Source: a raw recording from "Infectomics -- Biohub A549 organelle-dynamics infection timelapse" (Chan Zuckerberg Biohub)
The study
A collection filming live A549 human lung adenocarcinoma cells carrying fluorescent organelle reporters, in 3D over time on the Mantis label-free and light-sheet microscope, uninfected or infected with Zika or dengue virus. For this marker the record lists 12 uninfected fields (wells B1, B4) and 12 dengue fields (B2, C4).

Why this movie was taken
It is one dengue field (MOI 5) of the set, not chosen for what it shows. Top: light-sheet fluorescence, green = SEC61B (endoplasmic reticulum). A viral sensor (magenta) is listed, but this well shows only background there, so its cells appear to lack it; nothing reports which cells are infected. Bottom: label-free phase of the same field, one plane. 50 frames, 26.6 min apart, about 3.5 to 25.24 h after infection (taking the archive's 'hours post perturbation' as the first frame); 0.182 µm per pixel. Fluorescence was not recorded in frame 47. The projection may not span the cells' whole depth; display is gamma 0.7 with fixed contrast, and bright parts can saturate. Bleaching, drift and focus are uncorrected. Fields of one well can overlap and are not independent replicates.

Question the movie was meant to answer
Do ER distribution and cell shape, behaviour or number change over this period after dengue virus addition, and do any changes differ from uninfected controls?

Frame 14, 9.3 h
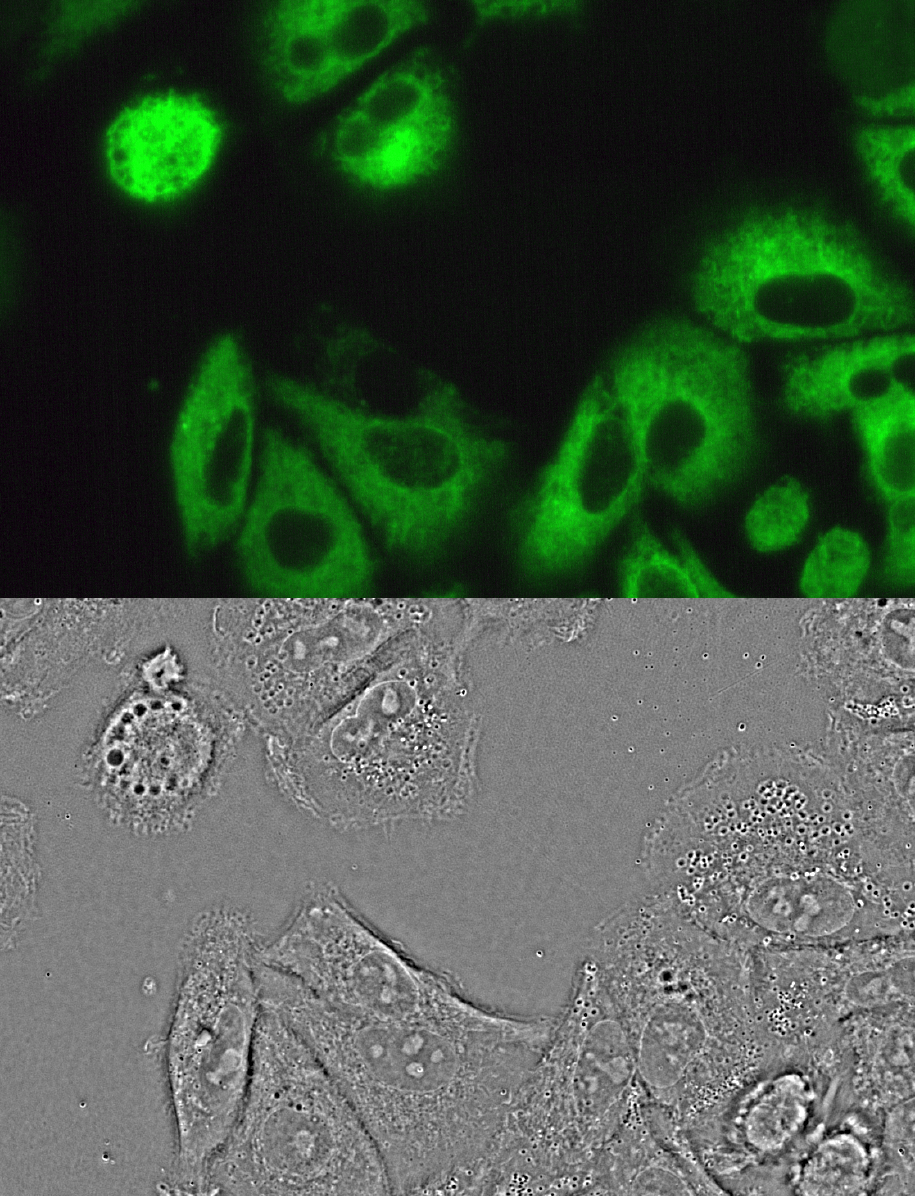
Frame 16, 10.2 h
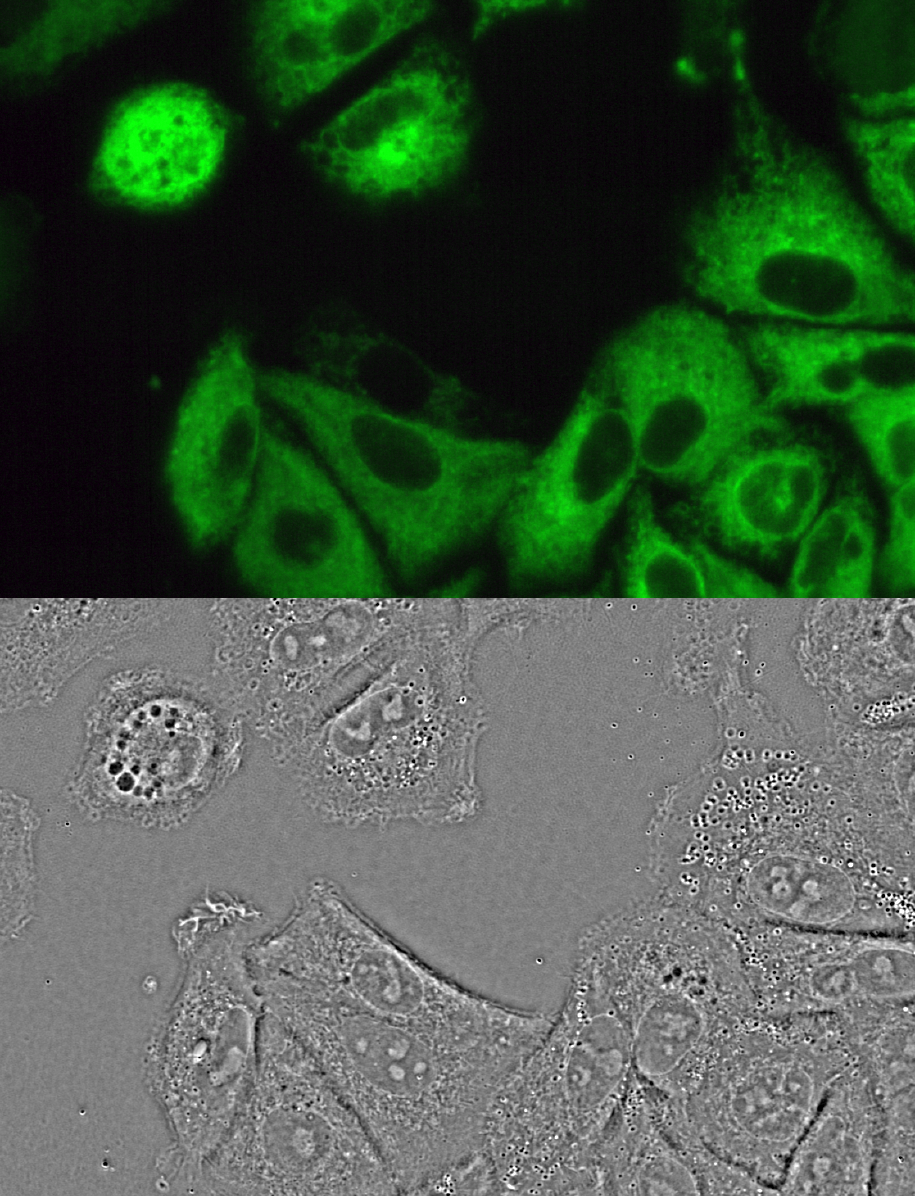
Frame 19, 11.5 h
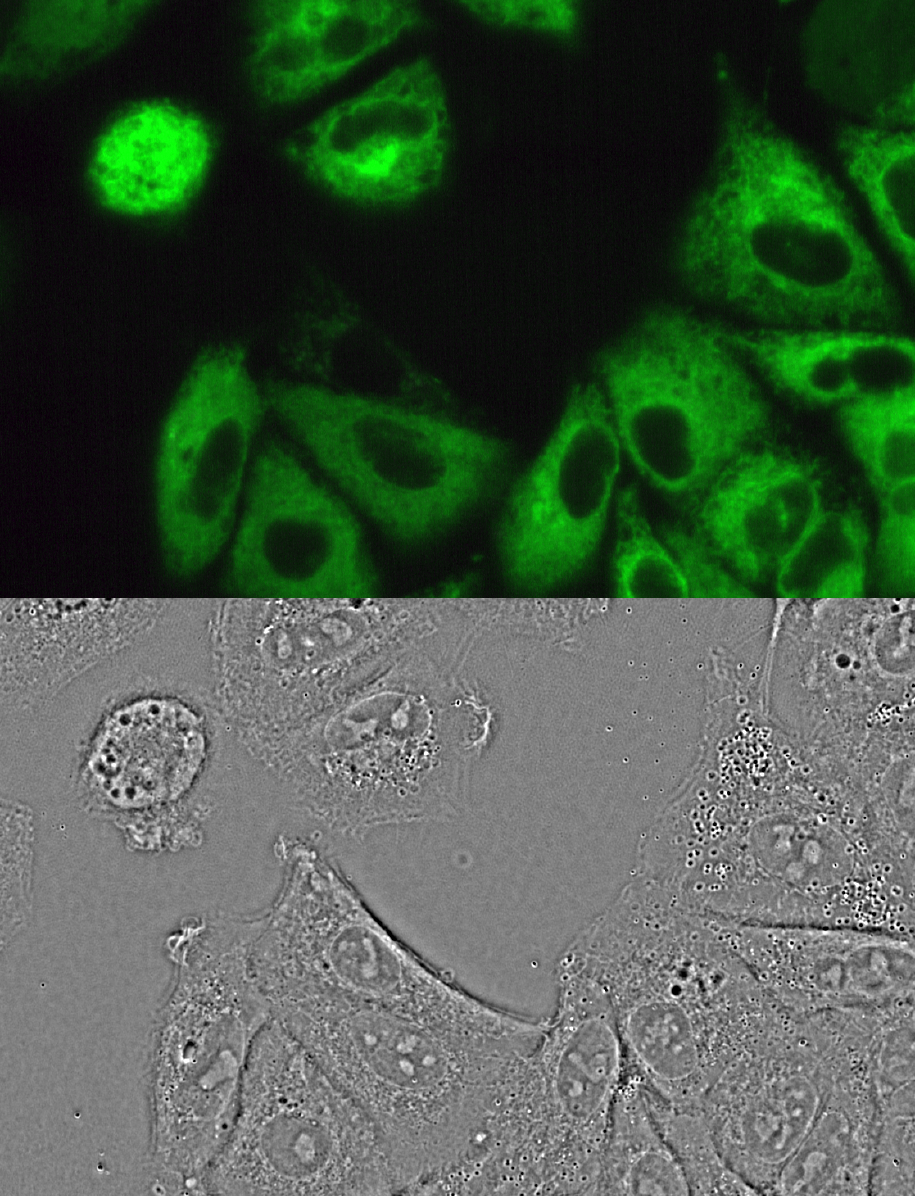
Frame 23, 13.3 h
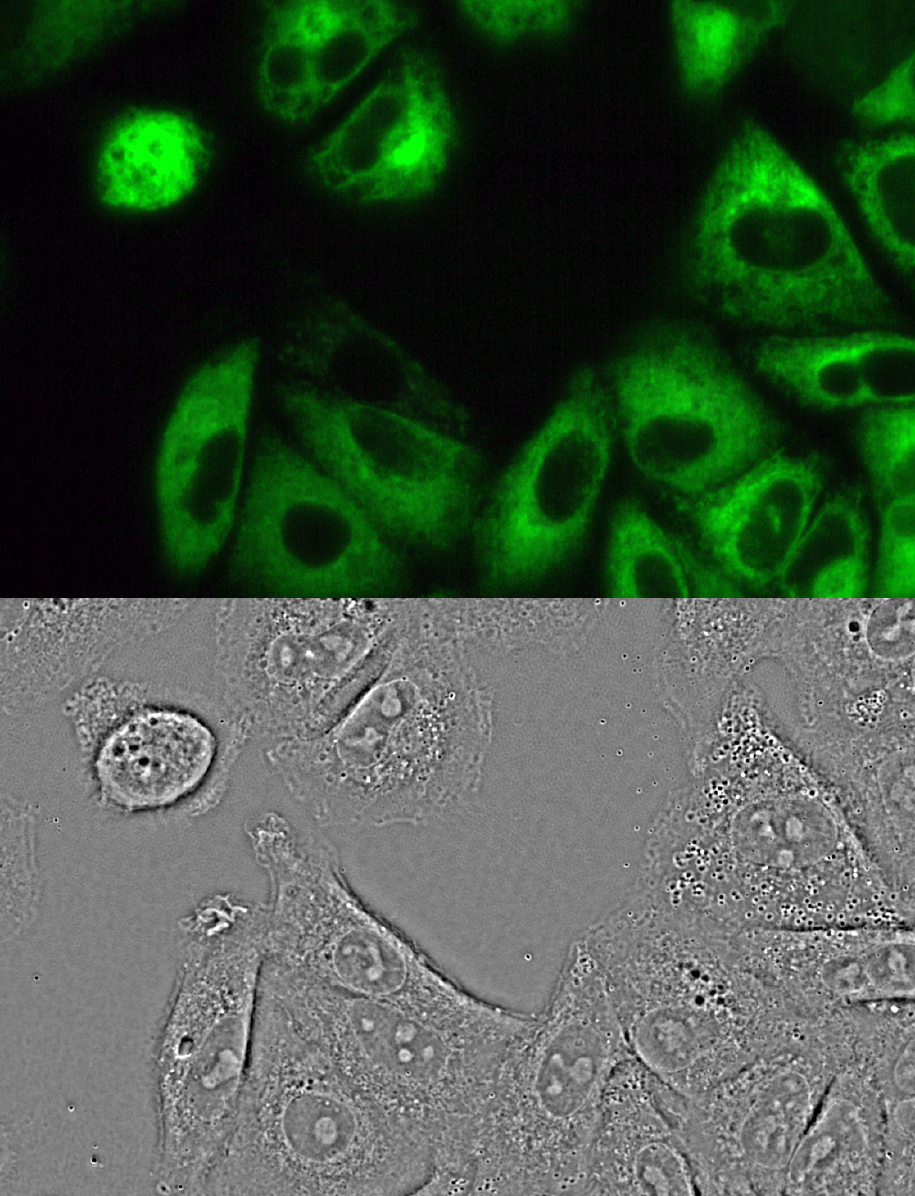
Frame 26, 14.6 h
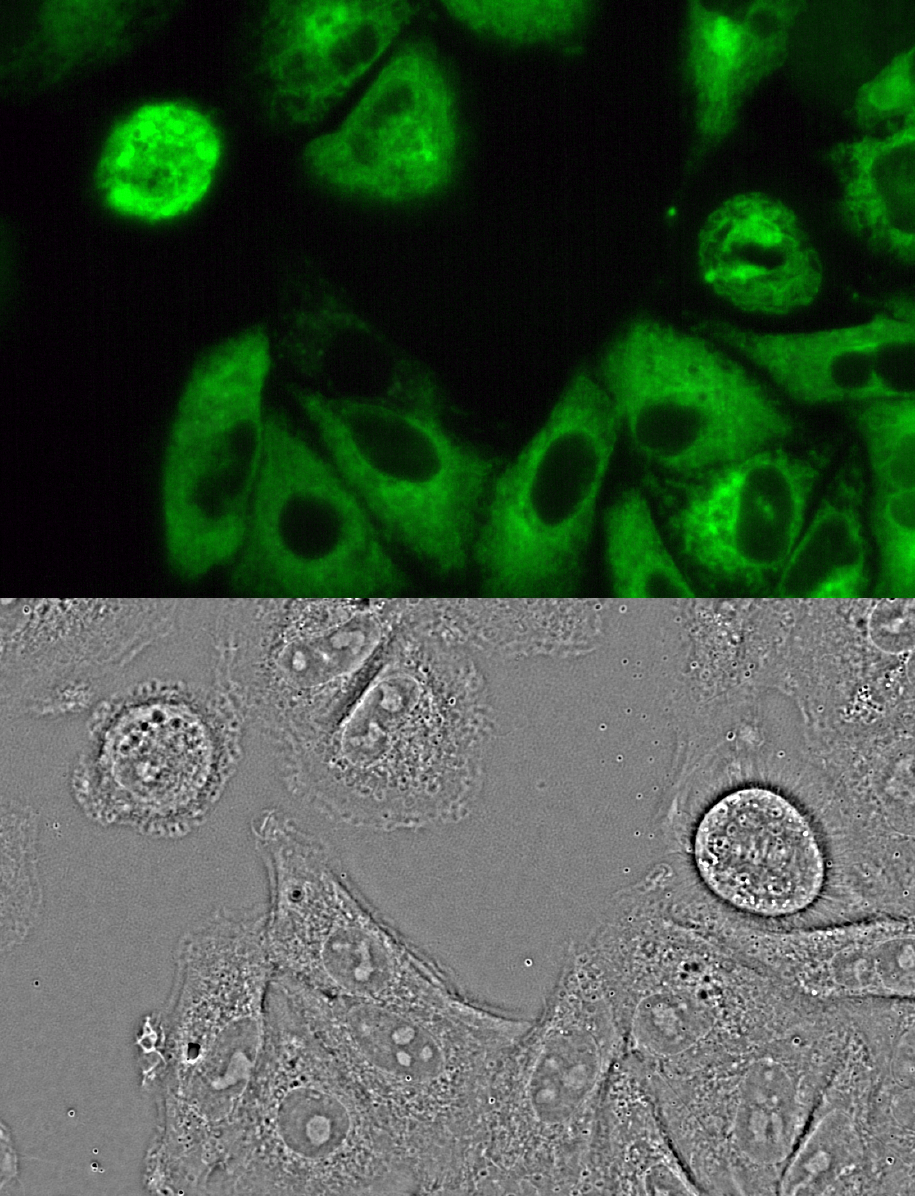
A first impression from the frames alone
An intranuclear SEC61B streak seems to recur across mitosis, then compacts into a short bright bar. Seen: the mother's nucleus carries streaks at about 7.9-8.4 h. The larger daughter has a cross-like streak from 10.2 h, which becomes by about 20-25 h a short, sharp bar that stands out while the cytoplasmic signal dims. It stays with the nucleus through the gathering and release of the neighbouring ER mass. Known: the envelope breaks down in mitosis, so a fold cannot simply persist through it. Inference: something may re-seed an invagination in the same lineage (chromatin shape, a lamina defect, trapped ER), and it may mature into a stable nucleoplasmic-reticulum tubule. The compaction is not explained in the notes.

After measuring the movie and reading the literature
Nuclear fold seen before and after cell division
In one lung cancer cell the nucleus folded inward just before division and one daughter's nucleus re-formed around a pocket of endoplasmic reticulum that was later seen as a short bright bar; similar folding occurs in uninfected cells, although none of the uninfected nuclei examined showed a bar this bright.

Three things this movie cannot settle come first. With only a projection and no lamin marker, an envelope-lined channel open to the cytoplasm is inferred. With no fold-free mother among six divisions, inheritance is untestable. And the centrosome was not imaged.

What is seen is one lineage. The mother's nucleus is clear in frames 7-8, folds in frames 9-12 with a thin SEC61B line in frame 11, and is mitotic by frame 13. This fits folding just before envelope breakdown. In one of two daughters, frame 15 shows a bent, two-lobed chromatin plate with ER in its hollow; in frame 16 the ER lies between lobes of one nucleus, then becomes a streak. A bright feature is present in all 34 recorded frames to frame 50. It need not have passed through mitosis.

Whether it is one structure throughout is less sure. It is a round spot in frames 24-25, and the bar later lies at about 60-90 degrees, having turned more than the nucleus. Two successive folds are possible.

Compaction is only partly right. Length is 4-6 µm, falls in frames 24-28, rises in 29-37, and ends at 1.9-2.9 µm after an abrupt change at frames 37-38 as the ER mass disperses. The bar is no brighter late than early; the cytoplasm dims by half. Projection, focus or tilt could produce the change in length, and the apparent bridge to the nuclear edge could be glow from the ER mass.

Folding itself is ordinary. Mothers folded or notched before 6 of 6 divisions followed (unblinded, chosen from crops viewed), four of them uninfected; 4 of 12 daughters, or 5 with an edge spot, carried a streak. So most daughters of folded mothers have none. B1_001000 gives the nearest match, in an irregular nucleus. Streaks also persist without division.

Against a complete match, the control bar measured is dimmer than its cytoplasm at frames 41-50 (0.55-0.91), whereas this one is 1.5-2.1 times brighter, and the crude scan rate is highest in the main movie. One cell of unknown infection state cannot link that to dengue.

The record has no paper. The nearest opened paper, a review, recounts the 1997 proposal that intranuclear channels are invaginations left unresolved at envelope reassembly; another says they can form without mitosis. What remains new is one live example, of modest interest. A z-stack with a lamin marker and blinded sister-pair counts would decide it.

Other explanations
1. Lineage-specific re-seeding (lamina defect, chromatin shape): about 10%. For: mother and daughter both show a streak. Against: only 1 of 2 daughters here; the other main-movie division (fold frame 25, mitosis 26) gave 0 of 2 lasting bars, with at most faint spots. Not testable without fold-free mothers.
2. Groove above or below the nucleus, merged by projection: about 20%, can overlap the main explanation. For: no z-stack, abrupt change at frames 37-38, bar turning more than the nucleus. Against: it starts between two lobes and stays near the nuclear middle.
3. Dengue changes the bar's brightness or persistence: about 10%. For: 0 matching bright bars in controls. Against: folding and streaks occur in 3 of 3 uninfected movies; the one other dengue well opened (C4_002001) has the lowest scan rate (0.03); infection of this cell is unknown.
4. Closed ER fragment trapped in the nucleus: about 15%. For: late bar isolated in plane. Against: signal reaching the nuclear edge on the ER-mass side in frames 29-37, 0.28-0.73 of peak, but glow from that bright mass could produce this.
5. Two successive folds, not one: about 20%. For: round spot at frames 24-25 and new orientation afterwards. Against: a feature in every recorded frame.
6. Splice or saturation: under 2%.

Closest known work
Nearest opened: PMC9243388 (passages), a review reporting the Fricker et al. 1997 hypothesis that intranuclear channels come from invaginations unresolved at envelope reassembly. Same: the mechanism inferred here. Differs: hypothesis, no A549 time-lapse in the passages read. What is left as new: one live example in which ER in a telophase hollow is followed to an intranuclear bar.
PMC5547041 (opened at passages): NR may form in interphase without mitosis, which it says excludes several models. This counts against mitosis as the only route.
PMC13327547 (opened at passages): in U2OS cells expressing progerin, folds and lobulation appear only after mitosis. Differs: mutant lamin.
PMC11239909 (abstract), PMC7262599 and PMC10791920 (abstracts): background only, not opened.
Fricker et al. 1997 itself was not found in the searchable collection.

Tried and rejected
Watershed nucleus masks failed in about a third of frames; only good-mask frames are cited, for nuclear orientation. A mask-free local measure replaced them, with one clear trace failure (frame 31). A check returned no output and a check stopped on a missing module. The scan detects the known bar (contrast 1.2-3.05 in frames 26-50) but missed its threshold at frame 23 and skipped other frames of this nucleus; it also counts gaps between nuclei, edges and noise. Its rates (main 0.24, controls 0.07-0.14, other dengue 0.12 and 0.03) are not prevalence. Rejected or unsupported: steady compaction, demonstrated inheritance, and dengue as the cause of the folding.

